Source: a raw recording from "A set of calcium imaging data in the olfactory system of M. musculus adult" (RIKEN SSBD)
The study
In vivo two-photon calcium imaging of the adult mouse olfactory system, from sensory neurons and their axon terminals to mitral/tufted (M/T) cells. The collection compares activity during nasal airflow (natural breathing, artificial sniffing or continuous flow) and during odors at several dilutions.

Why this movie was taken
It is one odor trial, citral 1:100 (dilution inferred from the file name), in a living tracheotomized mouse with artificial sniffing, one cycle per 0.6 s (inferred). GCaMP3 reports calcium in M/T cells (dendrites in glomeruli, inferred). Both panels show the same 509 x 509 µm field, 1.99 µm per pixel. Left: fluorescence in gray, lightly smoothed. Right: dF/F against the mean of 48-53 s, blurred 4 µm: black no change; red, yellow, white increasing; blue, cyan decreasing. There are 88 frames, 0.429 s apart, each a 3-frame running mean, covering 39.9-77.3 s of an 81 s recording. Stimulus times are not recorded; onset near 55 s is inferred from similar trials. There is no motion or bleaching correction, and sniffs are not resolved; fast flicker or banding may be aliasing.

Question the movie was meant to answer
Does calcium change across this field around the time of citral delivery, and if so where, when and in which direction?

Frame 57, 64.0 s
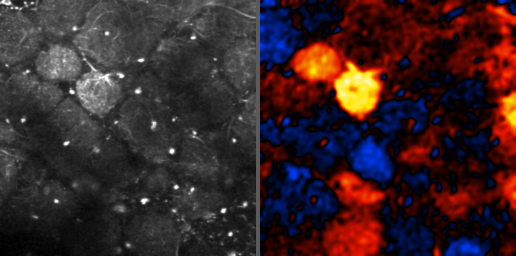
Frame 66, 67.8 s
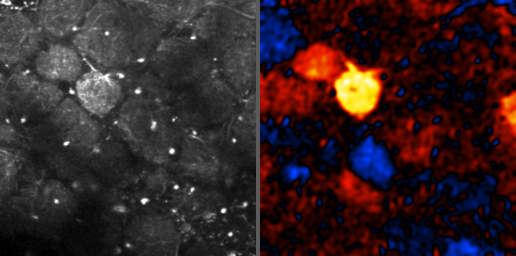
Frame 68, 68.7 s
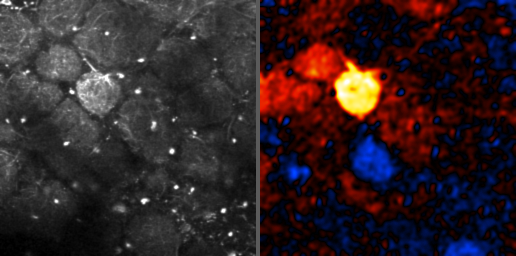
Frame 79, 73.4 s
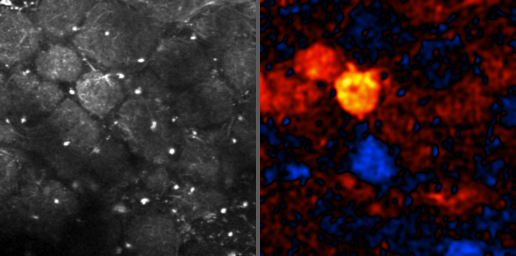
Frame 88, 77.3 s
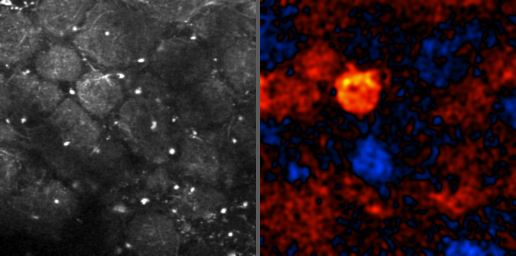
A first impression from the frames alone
The most strongly excited glomerulus rises again at probable odor offset, then fades over more than 8 s. Frames: after a 10 s decline to about 79% at 66.9 s it turns upward to about 104% at 68.7 s while the plateau glomerulus and opposite-edge glomeruli shut down, then runs down to about 39% at 77.3 s. Inference: one glomerulus gives both a strong on-response and an off-response. Lingering odor could lengthen the tail but should not raise calcium. Candidates are release from feedback inhibition of its axon terminals, recovery of adapted or blocked sensory neurons as concentration falls through their best range, or a flow change at valve switching.

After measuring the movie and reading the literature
Strongest smell-map unit rises again when odor ends
In one mouse smelling citral, one of eight strongly excited spots in the smell map, the brightest one, gives a second, smaller rise at the probable end of the odor and then fades over more than eight seconds, in both of two trials; why it does so is untested.

No blank valve switch, odor trace, dilution series or sensory-terminal recording exists here, so the cause is untested and odor offset near 67 s is inferred.

When citral reaches this mouse, many glomeruli light up, others dim, and the lower of two round neighbors becomes the brightest. Its calcium sags for ten seconds and then turns upward as several excited neighbors switch off. I confirm this. The signal goes from +101% at 67.0 s to +132% at 68.7 s, then runs down with a time constant near 9 s and is still about +50% at the end. The same step measure on the quiet baseline never exceeds 4 points. It repeats in the one other movie, a second trial of apparently the same field: 86 to 142%, same peak time, same tail, though the step is almost twice as large.

Of 8 strongly excited regions, only this one rises in both trials; 5 fall in both, its partner falls in one and is flat in the other, and one is unclear. All 8 of 49 strongly excited tiles that rise lie on it. The first reader's account still needs a correction: 5 of 6 weakly excited or suppressed regions around it rise in the same window. The sixth stays suppressed to the end.

The raw-data treatment could not produce this. A three-frame mean blurs timing by about 0.4 s but cannot create a sustained rise; sniff aliasing on the baseline is under 0.5 points; motion, saturation and brightness are excluded.

Inferred best explanation: inhibition recruited by the odor is withdrawn as citral clears, unmasking a slowly decaying drive. I give an off-linked neural rise about 80% and this cause about 37%. The sensory rival, about 33%, is nearly equal: adapted or blocked receptor neurons may recover as concentration falls, so lingering odor could raise calcium, contrary to the first reader's premise. Against release of inhibition stand the region that stays suppressed, the 7 of 8 strong regions without a rise, and the tail. Against the sensory account, this region is not earliest at onset. A flow change (15%) and a late odor surge (8%) are not excluded.

The record has no paper text and the probable source paper was not found, so its Figure S4 may already plot this. The nearest paper opened, PMC13066794, describes persistent off-activity and rebounds in mouse M/T dendrites and suggests release of inhibition; it even mentions ON excitation followed by OFF activation. What is left is one example, in one field, of the strongest ON region also rising at offset: a new case of a known kind.

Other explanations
1. Sensory input itself rises as concentration falls (relief of adaptation, depolarization block or receptor inhibition), then decays with residual odor: about 33%. FOR: the tail is specific to this region among the strong ones, except a weaker one in its partner; the biggest responder may be the most adapted. The first reader's premise that lingering odor cannot raise calcium holds only for a monotonic dose-response. AGAINST: its onset was not earliest (half-rise 56.1 and 55.9 s; bottom and lowmid 55.5-55.6 s), so it is not simply the most sensitive; it stood near +100% before offset, so was not blocked outright. Untested.
2. Flow or pressure change at valve switching: about 15%. FOR: the series studies airflow; regions rise together. AGAINST: mixed signs and the long tail. No blank, so not excluded.
3. Late odor surge or second valve event near 67 s: about 8%. AGAINST: 5 of 8 strongly excited regions fall in both trials. No detector trace.
4. Light spilling from neighbors: about 3%. The step here (about 11-23 gray units) exceeds the left neighbor's (about 8), and the stalk rises too.
5. Motion, focus, bleaching, saturation, averaging, aliasing or display scaling: about 2%. A 3-frame mean can blur and shift by about 0.4 s but cannot create a rise of +31 or +59 points over several frames.
6. GCaMP3 decay alone cannot produce a rise.
The remainder is unassigned.

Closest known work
- PMC13066794 (passages read): nearest. Two-photon imaging of M/T dendrites in mouse glomeruli, 5 s odors; OFF activity persists, ON and OFF patterns are anticorrelated, suppressed glomeruli rebound; the discussion mentions a transition from ON excitation to OFF activation or inhibition and suggests release of inhibition. Same: cell compartment (inferred here), off-excitation, persistence, surrounding rebounds. Differs: GCaMP6f, other odors, ensemble measures. Left as new: only that the most strongly ON region (1 of 8 here) also rises at offset, in one field; that paper's mention of ON excitation followed by OFF activation may already cover it.
- PMC3578271 (passages read): OFF responses in juxtaglomerular neurons, verified with varied odor duration. Differs: interneurons; separate ON and OFF cells.
- PMC4219419 (passages read): mitral cells occasionally give off-responses; none detected in almost 1000 external tufted cell-odor pairs. Differs: single cells.
- PMC8059884 (passages read): glutamate input to M/T cells shows adapting, suppressive and slow post-offset decays, highly correlated with calcium; favors the sensory rival. No second rise at offset in the passages.
- PMC6397952 (passages read): M/T cells selective for concentration decrements. Differs: spikes, single-sniff scale.
- PMC7198493 (passages read): receptor-neuron silencing by depolarization, strong in OMP-deficient cells; lead for rival 1.
- PMC5951802 (passages read): glomerular responses decline until offset; same sag, no off-rise in the passages.
- PMC11908152 (passages read): non-monotonic concentration responses (title, model); found no offset treatment.
- PMC7335155 (citation passage only): lead on sensory antagonism.

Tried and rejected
- Motion or focus jump: shift at most 0.45 px, no step at 66-69 s.
- Noise: same measure on baseline, at most 4-5 points in this ROI; z 18.9 and 17.8.
- Global brightness change: flat mean, mixed signs.
- Saturation: 0-0.16% of ROI pixels at offset.
- Averaging or sniff aliasing: alias-band amplitude 0.3-0.5 points on baseline; the rise spans about 4 frame intervals.
- Uniqueness in the field: rejected; 5 of 6 weakly excited or suppressed regions also rise. Uniqueness among strong ON regions: kept, 1 of 8.
- 'All other strong regions fall': rejected; 5 of 8 fall in both trials, the partner is flat in one and top-right is unclear.
- 'Most sensitive receptor, hence earliest onset': not supported.
- Ordering of causes by latency: abandoned, running mean too coarse.

